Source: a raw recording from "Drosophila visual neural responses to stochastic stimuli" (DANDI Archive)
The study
The authors image neurons of the motion-detection circuit in the optic lobe of living Drosophila by two-photon microscopy during visual stimulation. They alter ion channel expression in single cell types to ask how the timing of inputs to the direction-selective T4 and T5 cells relates to speed tuning. Tm3 is an excitatory medulla input to T4.

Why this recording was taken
It is one of many made to measure the responses of individual cell types with and without manipulation. This is a female control fly (Tm3_ArcLD, no manipulation listed); other flies in the set carry slowpoke potassium channel RNAi in Tm3. Tm3 neurons express the voltage indicator ArcLight, which dims slightly on depolarisation. One greyscale panel shows fluorescence, excited at 930 nm. The clip covers 0 to 59.69 s in 195 frames, each averaging 4 raw frames, from late in a longer recording (raw frames 9136-9915 of 10060). Times assume 13 Hz; the series header says 3 Hz, taken to be an error. Stimulus content and times are not stored, and the scale is unknown. Stored frames appear already motion-corrected, which can leave black margins and jumps. Smoothing is 1 px, contrast is fixed, and bleaching is uncorrected. Voltage signals may be too small to see; horizontal stripes or uniform flicker are probably stray stimulus light. The clip was not chosen for its content and orientation may be rotated or mirrored.

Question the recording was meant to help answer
How does the membrane voltage of Tm3 neurons in a control fly vary over time during visual stimulation?

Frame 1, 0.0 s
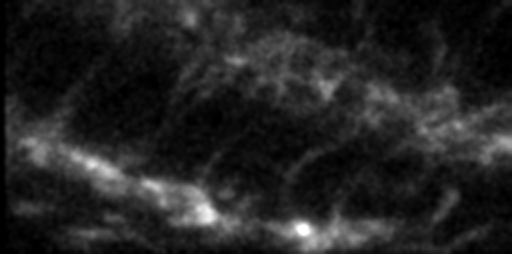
Tm3 neurons carry brightness increments through the medulla, one of the layered visual neuropils of the fly optic lobe. From other work, photoreceptors drive L1, which hyperpolarises when light rises and releases less glutamate, while Tm3 depolarises. A glutamate-gated chloride channel is needed for this, but removing it from single cell types leaves the ON response, so GABA and other routes share the sign inversion (PMC6845231). Tm3 spreads branches in M1 and M5, and in M9-M10 gives acetylcholine to T4 dendrites (PMC5435463); it continues to the lobula. T4 compares such inputs across neighbouring points and delays, so the time course of Tm3 voltage helps shape speed tuning. This control fly gives the unmanipulated time course, against which knockdown of the slowpoke calcium-activated potassium channel can be judged.

Here ArcLight outlines Tm3 membrane in two bands of arbor, one dense with bright varicosities and one looser and mesh-like, with thin neurites running in the dark gap between them. These are probably two arborisation layers of the same population, but the frame does not identify which. The brightest swellings most likely reflect packed membrane or high expression, not voltage, since ArcLight dims on depolarisation and a single frame offers no baseline. The arbors look continuous and well labelled; their resting or stimulated state cannot yet be told. Each frame averages about 0.3 s, so faster transients will be blunted.

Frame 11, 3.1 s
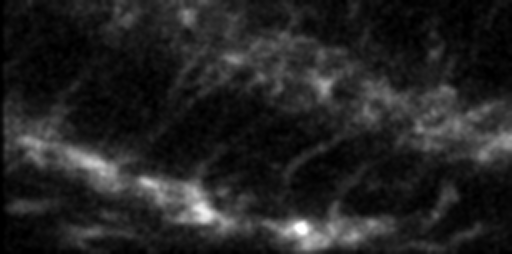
Tm3 shows no voltage change that can be read by eye over these three seconds: both arbor bands keep their brightness and their pattern of varicosities, with no lasting dimming that would mark depolarisation across the population. This does not mean the cells are silent. Medulla neurons of this kind signal mostly with graded potentials, and ArcLight typically changes by only a few percent for such swings. Columns viewing different parts of the stimulus may also depolarise at different moments, so their signals would cancel in a glance at the whole layer.

The thin neurites between the bands come and go, with one rising from the dense band clearer at 0.9 and 3.1 s than between. Slight movement of the brain through the focal plane probably explains this, since fine processes slip out of focus first. When sharp, they run most of the way between the bands, which supports the idea that columnar Tm3 cells link the two layers.

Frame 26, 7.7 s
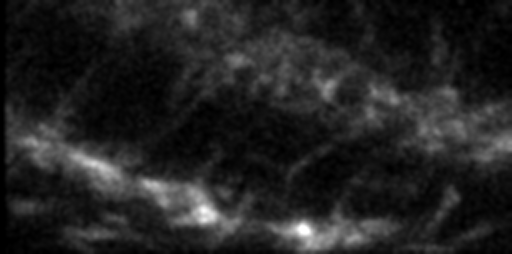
Tm3 still gives no voltage response that can be read by eye, but the tissue is moving in a regular way. Both arbor bands keep their pattern, and the brightest varicosities hold nearly the same intensity from 3.1 to 7.7 s. Fine detail in the arbors, by contrast, alternates between sharper and softer about every other frame, an apparent rhythm near 1.6 Hz. Several neurites between the bands are sharp at 5.5 s, while at 4.6 and 7.7 s some fade and the looser arbor softens. Depolarisation should dim the membrane without blurring its outline, so this fits small, repeated movements of the brain better than a voltage signal. The heartbeat or another pump in the head could drive it, but nothing here reports the source, and with 0.3 s averages a faster rhythm could masquerade as this one.

When sharp, the neurites slant and curve in roughly the same direction, spaced along the layers. This suggests parallel Tm3 axons running along the medulla columns. In other work Tm3 branches span several columns and a cell cannot be assigned to just one (PMC5435463), so each axon probably carries increments pooled over a small patch of visual space.

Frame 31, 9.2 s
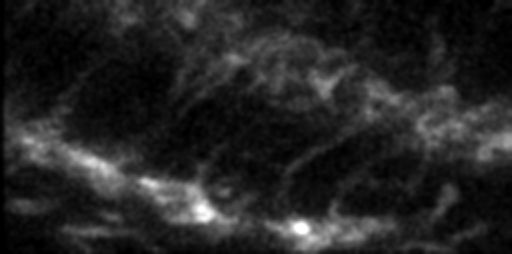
Tm3 voltage remains unreadable by eye: from 7.7 to 9.2 s the dense arbor and its brightest varicosities show no sustained dimming, and the small differences between frames do not build in one direction. Any depolarisation here is either too small, too brief or too local to show in single 0.3 s averages.

The anatomy is clearer. Two neurites leaving the dense band can be followed further into the gap by 8.6 to 9.2 s, and a third joins the looser arbor, where fine strands also sharpen. One of these neurites appears at 8.0 s, almost vanishes at 8.3 s and returns, which again fits shifting focus rather than growth or voltage.

If these neurites are the Tm3 axons, they would carry graded signals from one arbor layer to the next. Their membrane properties, including potassium conductances such as slowpoke, could then help shape the signal's timing before it reaches T4, though these frames do not test that.

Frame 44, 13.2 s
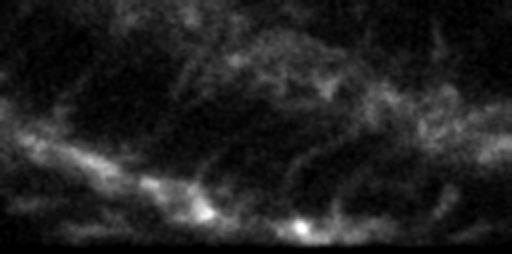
Tm3 still shows no readable voltage response. From 9.2 to 12.6 s both arbor bands keep their brightness and varicosities. At 12.9 to 13.2 s the brain starts to shift: both arbors soften and dim by about 5%, including the brightest swelling, and the neurites weaken, though three can still be followed. This should not be taken as depolarisation: outlines blur as well as dim, an empty margin opens beside the dense band, and labelled tissue enters at that band's end, showing that the brain moved and motion correction shifted the image. The fly probably moved, perhaps through muscle activity in the head, though the cause cannot be seen.

Before that shift, Tm3 processes reveal more of their path. By 12.0 to 12.6 s one neurite from the dense band reaches further across the gap, and thin strands sharpen on the far side of the looser arbor. Some labelled cells therefore probably extend beyond this layer, as Tm3 does toward its cell body at one end and the lobula at the other; which end this is stays unresolved.

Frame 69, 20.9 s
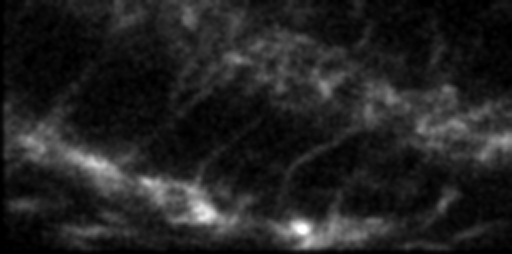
The brain settles back after the disturbance at 13.2 s, and Tm3 arbors regain their former pattern, still with no readable voltage response. Both bands are faintest from 14.5 to 15.4 s, roughly 10 to 15% below their earlier level, and blurred, then recover unevenly over the next several seconds; the dense arbor again resolves into separate varicosities by 18.5 to 20.9 s. In other recordings Tm3 responds to light increments quickly and transiently, so a dimming that blurs outlines and takes seconds to reverse fits tissue movement better than depolarisation. Brightness does not return fully: both bands and the two large swellings stay about 2 to 5% dimmer than before the shift. Because the loss comes with the shift, after steady brightness until then, a slightly different resting depth is a likelier cause than bleaching, though a small lasting depolarisation cannot be excluded.

By 20.9 s one neurite can be followed almost from the dense band to the looser arbor, and another rises most of the way across. This strengthens the view that single Tm3 cells span the two layers, so a graded depolarisation in one could spread to the other. Voltage measured during the blurred seconds would be unreliable unless motion were accounted for.

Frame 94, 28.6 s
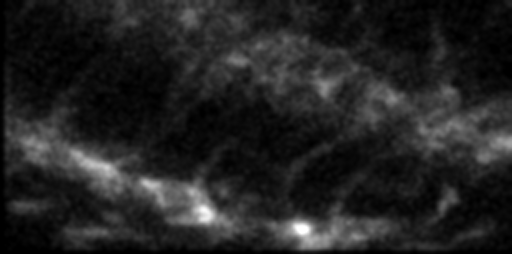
Tm3 neurons hold a steady labelled structure over these eight seconds, and no voltage response can be read by eye. The brightest varicosities stay nearly constant from 20.9 to 28.6 s, with no progressive loss across the dense arbor, so bleaching is not obvious on this timescale and the tissue has stayed settled since the earlier shift.

The neurites between the layers fade and return separately. At 22.2 to 23.4 s, one leaving the dense arbor beside its brightest swelling can be followed in a curve toward the looser arbor, while its neighbour weakens; that neighbour is clear again at 24.6 and 27.4 s. Columns could depolarise at different times, but ArcLight's usual change of a few percent would not make a process almost vanish. More probably these neurites lie at slightly different depths and small movements favour one, then another. The newly traced path adds another probable columnar link between layers.

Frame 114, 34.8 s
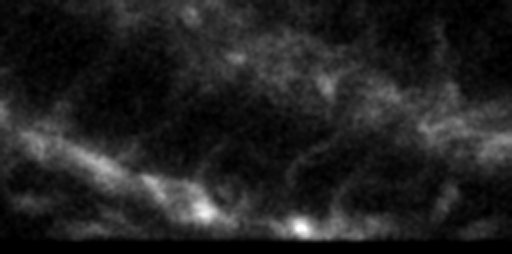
Tm3 shows no readable voltage response before the brain shifts again, much as it did at 13.2 s. The movement begins at 33.8 to 34.2 s, when an empty margin opens beside the dense band and labelled tissue enters at its end. By 34.8 s the dense arbor loses its sharp varicosities and the looser mesh smears. Arbor brightness has fallen by only about 2 to 4% at that moment, so outlines are lost well before much light is, which fits the brain moving or slipping out of focus better than depolarisation. The middle neurite can still be made out, bend included. A second such event suggests intermittent movement by the fly, though the cause is not visible and a link to the stimulus cannot be tested.

Before the shift, the middle curved neurite meets the looser arbor clearly from 29.5 to 33.8 s, and fine strands also rise from the far end of the dense band. These processes slant the same way, so Tm3 axons linking the layers probably recur along the whole stretch of neuropil in view.

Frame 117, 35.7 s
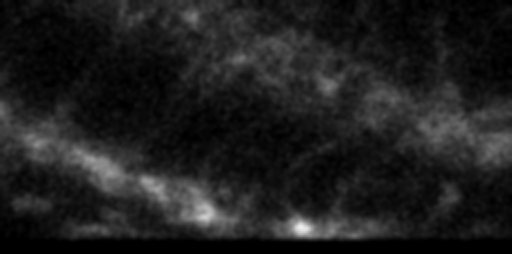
The brain has not settled back after the shift that began near 34 s. Tm3 processes keep slipping out of the imaged plane, and no voltage response can be separated from that movement. The curved neurite in the middle of the gap loses its bend nearest the dense arbor by 35.1 s and is only a faint strand by 35.7 s. The neurite beside the first large swelling fades over the same second, losing most of its contrast.

That swelling also dims by about a fifth at 35.4 to 35.7 s, while its bright neighbour falls by roughly a tenth or less and both arbors by about a tenth. A graded depolarisation could contribute a few percent, but such unequal losses and the near-loss of whole neurites point to a change in depth or tilt. Thick varicosities span more depth than thin axons, so they should survive such a shift better. The margin beside the dense band is at its widest at 35.4 s, so the tissue is still displaced.

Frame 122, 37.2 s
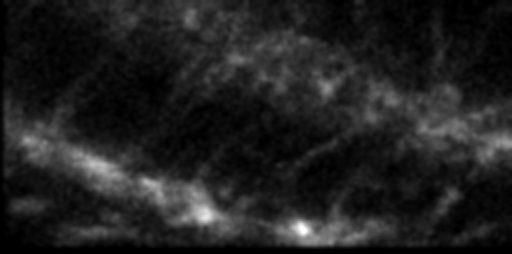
Tm3 processes come back into view as the brain settles, and still no voltage response can be read by eye. The middle curved neurite is traceable again by 36.0 s and regains its bend toward the dense arbor by 36.9 s, while the looser arbor recovers its mesh. The neurites return along their earlier paths, which supports the view that movement hid intact cells at 35.7 s. Recovery is not smooth: both arbors soften again at 36.6 s, and by 37.2 s the bend has faded. The margin beside the dense band narrows as another opens at its end, so the tissue also moves sideways.

Faint strands now rise from the dense arbor beside its other bright swelling and near its far end, slanting like the rest. They are probably further Tm3 axons. Sharpness mostly returns within about a second and a half, but brightness lags: at 37.2 s the arbors and the first swelling are still several percent, up to a tenth, below their level before the shift. Speed of recovery alone would not separate movement from voltage; the changes in outline do that better.

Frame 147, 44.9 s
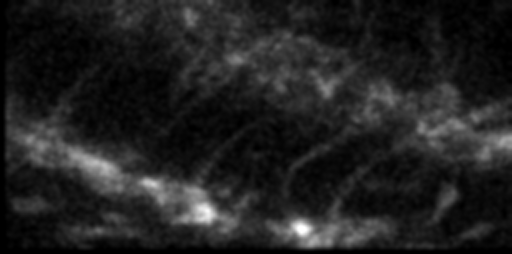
Tm3 arbors settle again after the disturbance near 35 s, still with no voltage response readable by eye. Arbor and swelling brightness finishes recovering by about 38.5 to 39 s, some three seconds after its low point, and then holds to 44.9 s, with no shared dimming that would suggest sustained depolarisation in that stretch. The tissue does not return quite to its old place, since the margin beside the dense band stays wider than before the shift.

The neurites sharpen at 39.7 s, weaken by 41.2 s, and are sharp again at 44.9 s. At 42.5 s the two nearer the second bright swelling are clear while the one beside the first is faint. Small changes in depth or tilt of the tissue probably explain this better than voltage, because the thick varicosities barely change.

At 44.9 s three neurites can be followed together, each leaving the dense arbor steeply and then bending the same way toward the looser one. At 39.7 s a further strand nearly reaches the looser arbor. This repeated path strengthens the case for parallel Tm3 axons serving neighbouring, probably overlapping, patches of visual space, since Tm3 branches span several columns (PMC5435463). Axons outside the plane may be hidden between them.

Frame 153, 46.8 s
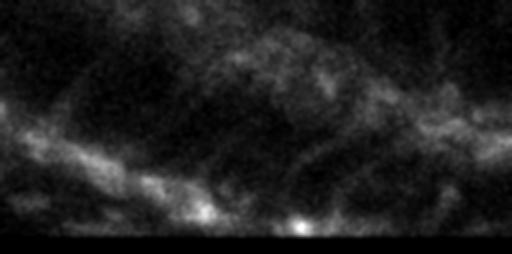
The brain is moving again, for the third time in this clip, and Tm3 still shows no voltage response that can be read by eye. Tm3 arbors hold their form until 45.8 s. By 46.2 s the empty margin beside the dense arbor widens, and by 46.5 s another labelled patch enters at that arbor's end, so the layer probably continues beyond the field.

Sideways movement seems to come before most of the focus loss. At 46.2 s the middle neurite has lost its bend near the dense arbor, yet its straighter stretch stays sharp; by 46.8 s all three neurites are faint and both arbors have softened, while the second bright swelling stays prominent. This again fits thin processes leaving the imaged plane better than depolarisation. The tissue moved in much the same way at 34.8 s, perhaps because the same muscles pull on it. The unequal gaps between the three shifts give no sign of a regular rhythm.

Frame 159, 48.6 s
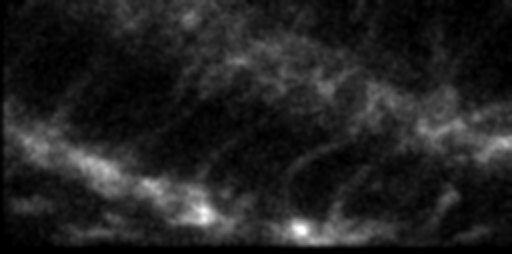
The brain settles back within about two seconds, and Tm3 processes return along their earlier paths, again with no voltage response that can be read by eye. The margin beside the dense arbor stays wide until 47.4 s and then narrows. Over the same period the middle neurite regains its bend, faintly at 48.0 s and clearly by 48.6 s, when it can be followed down almost to the second bright swelling. The neurites on either side of it are also clear by then. Both arbors and both large swellings are dimmest at 47.4 to 47.7 s, by about a tenth, and have nearly recovered by 48.6 s. This dimming lags the blur and displacement and reverses with them, so motion remains its likelier cause.

Recovery is uneven. Parts of two neurites sharpen at 47.1 s and fade at 47.4 s, while the tissue is still displaced. The middle neurite's straight stretch also returns before its bend, at 47.7 s, as it had outlasted the bend when the shift began. Its two parts therefore probably lie at different depths, so a single Tm3 axon crosses the imaged plane obliquely. Voltage compared along one axon would need the same depth at each moment.

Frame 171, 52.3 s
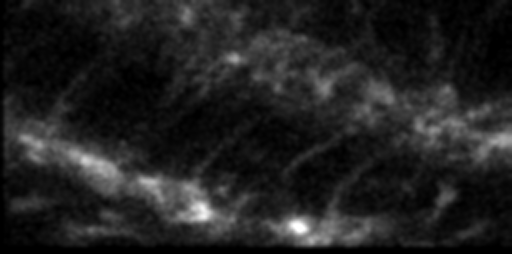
Tm3 still shows no voltage response that can be read by eye: the two large swellings and the dense arbor keep their brightness to within a few percent from 48.6 to 52.3 s, and no fresh margin opens, so the brain has largely settled.

The middle neurite's bend nevertheless weakens by 49.8 s and returns only faintly, as at 50.8 s, while its straight stretch stays sharp at 51.1 to 52.3 s. This happens without an obvious sideways shift, which supports the idea that the axon crosses the imaged plane obliquely and that small changes in depth decide which part is seen. Over the same seconds the neurite beyond the second swelling can be followed further toward the looser arbor, at 49.8 and again at 52.3 s. Opposite changes in neighbouring axons could in principle reflect cells seeing different light, but gain and loss of whole segments fits depth better.

A short process between the two swellings is also clearer at 52.3 s, perhaps the base of another Tm3 axon.

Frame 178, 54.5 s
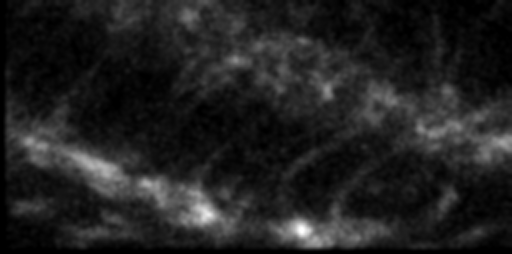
Tm3 still shows no voltage response that can be read by eye. The second swelling stays bright throughout, and the first looks only slightly weaker at 54.5 s, a change too small and too recent to separate from softer focus.

The axons keep passing through the imaged plane. The middle one shows its bend clearly at 53.2 to 53.5 s, has mostly lost it by 54.2 s and shows it again at 54.5 s. The tissue therefore still shifts slightly within a second, perhaps from muscle or haemolymph movement. Neighbouring axons do not follow in step: the one beyond the second swelling breaks up at 53.8 s, then forms a continuous arc toward the looser arbor at 54.2 to 54.5 s, as the one beside the first swelling shortens.

At 53.5 s another faint strand descends from the looser arbor toward the dense one, probably a further Tm3 axon.

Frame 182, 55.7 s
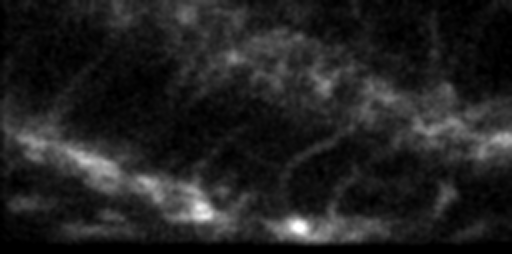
Tm3 axons still pass in and out of the imaged plane from one 0.3 s average to the next, and no voltage response can be read by eye. The middle axon curves almost down to the second bright swelling at 54.8 s, loses its bend at 55.1 s, shows it again at 55.4 s and keeps it at 55.7 s. The axon beyond that swelling stays a long arc until 55.4 s, then only its base near the dense arbor remains clear. Both large swellings hold their brightness, so these changes fit small shifts in depth or tilt better than voltage.

By 55.7 s the margin beside the dense arbor has widened slightly, but the middle axon's bend is clear, unlike at 46.2 s. Sideways movement therefore does not always take the same axon segments out of focus, and a fourth large shift cannot yet be claimed. The bend alone follows no clear beat. Across the whole arbor, however, sharpness has been alternating from frame to frame since about 48 s, at an apparent 1.5 Hz, close to the rhythm of the opening seconds. A regular pump such as the heart could move the tissue this way, but at this frame interval the true rate could be faster and the source is unseen.

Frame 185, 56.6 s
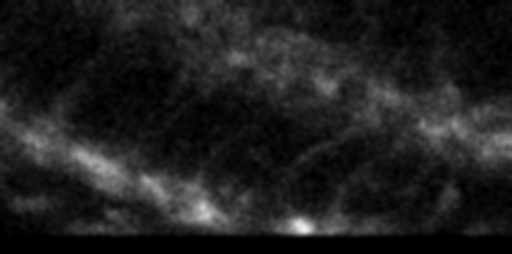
The brain shifts for a fourth time, which the slight widening at 55.7 s had only hinted at, and Tm3 still shows no voltage response that can be read by eye. At 56.0 s both arbors blur together and even the middle axon's straight stretch nearly vanishes. The margin beside the dense arbor keeps widening, and by 56.0 to 56.3 s a labelled patch enters at that arbor's end, as in all three earlier shifts. This repeated path probably reflects the same pull on the tissue, though its source is unseen.

The middle axon partly returns at 56.3 s with a faint bend; by 56.6 s its straight stretch is clearer and the bend is lost again, consistent with an oblique course. Both large swellings look weaker than at 55.7 s, the first more so by 56.6 s, when it is down by about a sixth, while most of the dense arbor has lost only a few percent. Depolarisation would dim ArcLight too, but the shared blur and displacement and the unevenness of the loss make motion the likelier cause, so any voltage trace here would be unreliable.

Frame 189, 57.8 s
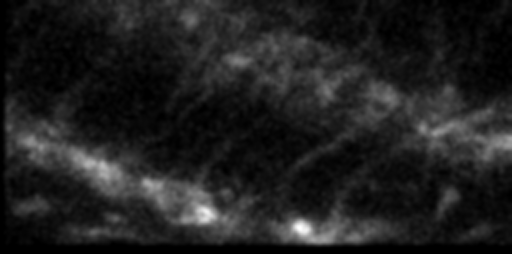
The brain settles back from its fourth shift, and Tm3 processes sharpen again with no voltage response that can be read by eye. The tissue is still blurred at 56.9 s, when the middle axon is only a faint strand. Both arbors regain fine structure from 57.2 s as the margin beside the dense arbor narrows and the labelled patch at its end slips out of view. The first swelling brightens again as its outline sharpens, which supports reading its earlier weakening as motion, although a small depolarisation hidden beneath it cannot be excluded.

The middle axon shows its bend at 57.5 s; by 57.8 s the bend is lost, but the straight stretch runs clearly into the looser arbor, again fitting an oblique course. Two parallel strands descend from the looser arbor by 57.5 to 57.8 s, probably further Tm3 axons that this slightly different depth brings into view.

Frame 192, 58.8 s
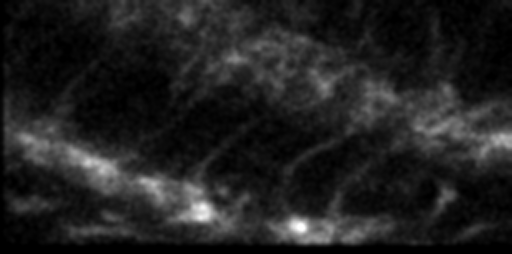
Tm3 axons return to the imaged plane together as the brain finishes settling from its fourth shift, and no voltage response can be read by eye. The middle axon regains its bend at 58.2 s and keeps it, reaching faintly down toward the second swelling by 58.8 s. The axon beyond that swelling forms a clear arc over the same frames. The one beside the first swelling lengthens, shortens at 58.5 s and lengthens again, so slight movement in depth or tilt probably persists. Both large swellings stay bright, with no shared dimming to suggest depolarisation. The margin beside the dense arbor rests slightly wider than before this shift, so the tissue does not return quite to its old place.

At 58.8 s one of the strands descending from the looser arbor can be followed faintly almost to the dense one, which strengthens its reading as another Tm3 axon. A strand rising from the dense arbor's far end is also clearer. The same axons have reappeared along their earlier paths after each shift, so movement hid them without obvious damage.

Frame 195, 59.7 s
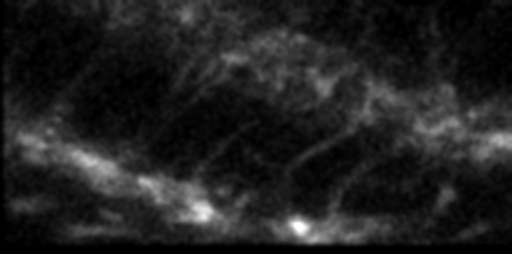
Tm3 shows no voltage response that can be read by eye as the clip ends; slight movement still decides which axon segments are visible. The middle axon keeps its bend at 59.1 s but loses most of it by 59.4 s, and at 59.7 s its straight stretch runs sharply into the looser arbor. Two parallel strands descending from that arbor are clear at the same moment, as at 57.8 s, though they no longer reach toward the dense one. This repeated combination suggests that the brain returned to a similar depth, where the parts of several Tm3 axons nearest the looser arbor share the imaged plane.

The axon beside the first swelling stays thin but can be followed most of the way across the gap at 59.4 and 59.7 s, while the one beyond the second shrinks to its base at 59.1 s and then lengthens into a long arc. Three parallel axons are therefore in view again at the end. Both large swellings stay bright. Tm3's voltage time course remains unresolved here, and would need motion-checked traces averaged against the stimulus.

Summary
Tm3 neurons carry light-increment signals through the medulla and, from other work, excite T4, so the timing of their graded voltage can shape speed tuning. Here ArcLight outlines Tm3 arbors in two bands, dense and looser, joined by slender, slanting axons; which layers these are is unresolved. Each cell probably serves a small patch rather than one column, since Tm3 branches span several (PMC5435463). By 20.9 s one axon can be followed almost from band to band, and at 44.9 s three run in parallel. Both arbors keep their arrangement throughout, and no voltage response can be read.

What visibly changes is the tissue's position. The brain shifts at about 13, 34, 46 and 56 s, blurring both arbors and hiding axons. Sharpness mostly returns within two seconds after the later shifts, but brightness takes longer after the second and several seconds after the first. Each shift leaves the tissue slightly further from its starting place. Between shifts the arbors sharpen and soften in a regular alternation, at an apparent 1.5 to 1.6 Hz (clearest at 0–12.6 and 18.5–33.5 s). Axons return along their earlier paths, so the cells show no obvious damage.

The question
Not at all, for the voltage time course, though a limit can be set. In the two quietest stretches (0–12.6 and 18.5–33.5 s) arbor brightness averaged over the population never dips by more than about 1.6% for a second, while an added 5% dip would almost always stand out. A large, shared, second-long depolarisation signal is therefore unlikely there. Smaller, briefer or local responses are not excluded: each frame averages 0.3 s, cells may respond at different moments, the brightest points of the second swelling are clipped, and stimulus times are missing. Larger dimming (13.2–17, 34–38, 46.5–48 and 56–57.5 s) comes with blur and displacement, so motion explains it better. Arbor brightness also falls in steps, about 3% after the first shift and 7% by 48.6–55.4 s, without a steady decline within the two quiet stretches. A new resting depth fits this better than bleaching alone, but a small lasting voltage change cannot be separated from it. The movie does show which seconds to exclude or correct before averaging traces to the stimulus.

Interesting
1. Tissue sharpness alternates at an apparent 1.5–1.6 Hz between shifts, and the dense arbor's position wavers with it. Heartbeat, another pump in the head, rhythmic fly movement or a vibration of the microscope could cause it; with this frame averaging the true rate may be faster. Sure of the alternation, unsure of the cause; the unaveraged frames, with the fly filmed or its heartbeat recorded, would test it. It could contaminate traces from thin axons.

2. The brain shifts four times, at shortening but few intervals, and labelled tissue enters at the same end of the dense arbor each time. A common source, such as head muscle or proboscis movement, could pull on it. Sure of the shifts, unsure of the cause; filming the fly during imaging, or immobilising those muscles, would test it.

3. Neighbouring Tm3 axons leave the dense arbor steeply, then bend the same way (44.9 s). The bend and straight stretch often disappear separately, so each axon probably crosses the plane obliquely. This could reflect the curvature of medulla columns. Moderately sure; a z-stack with sparsely labelled Tm3 cells would test it.

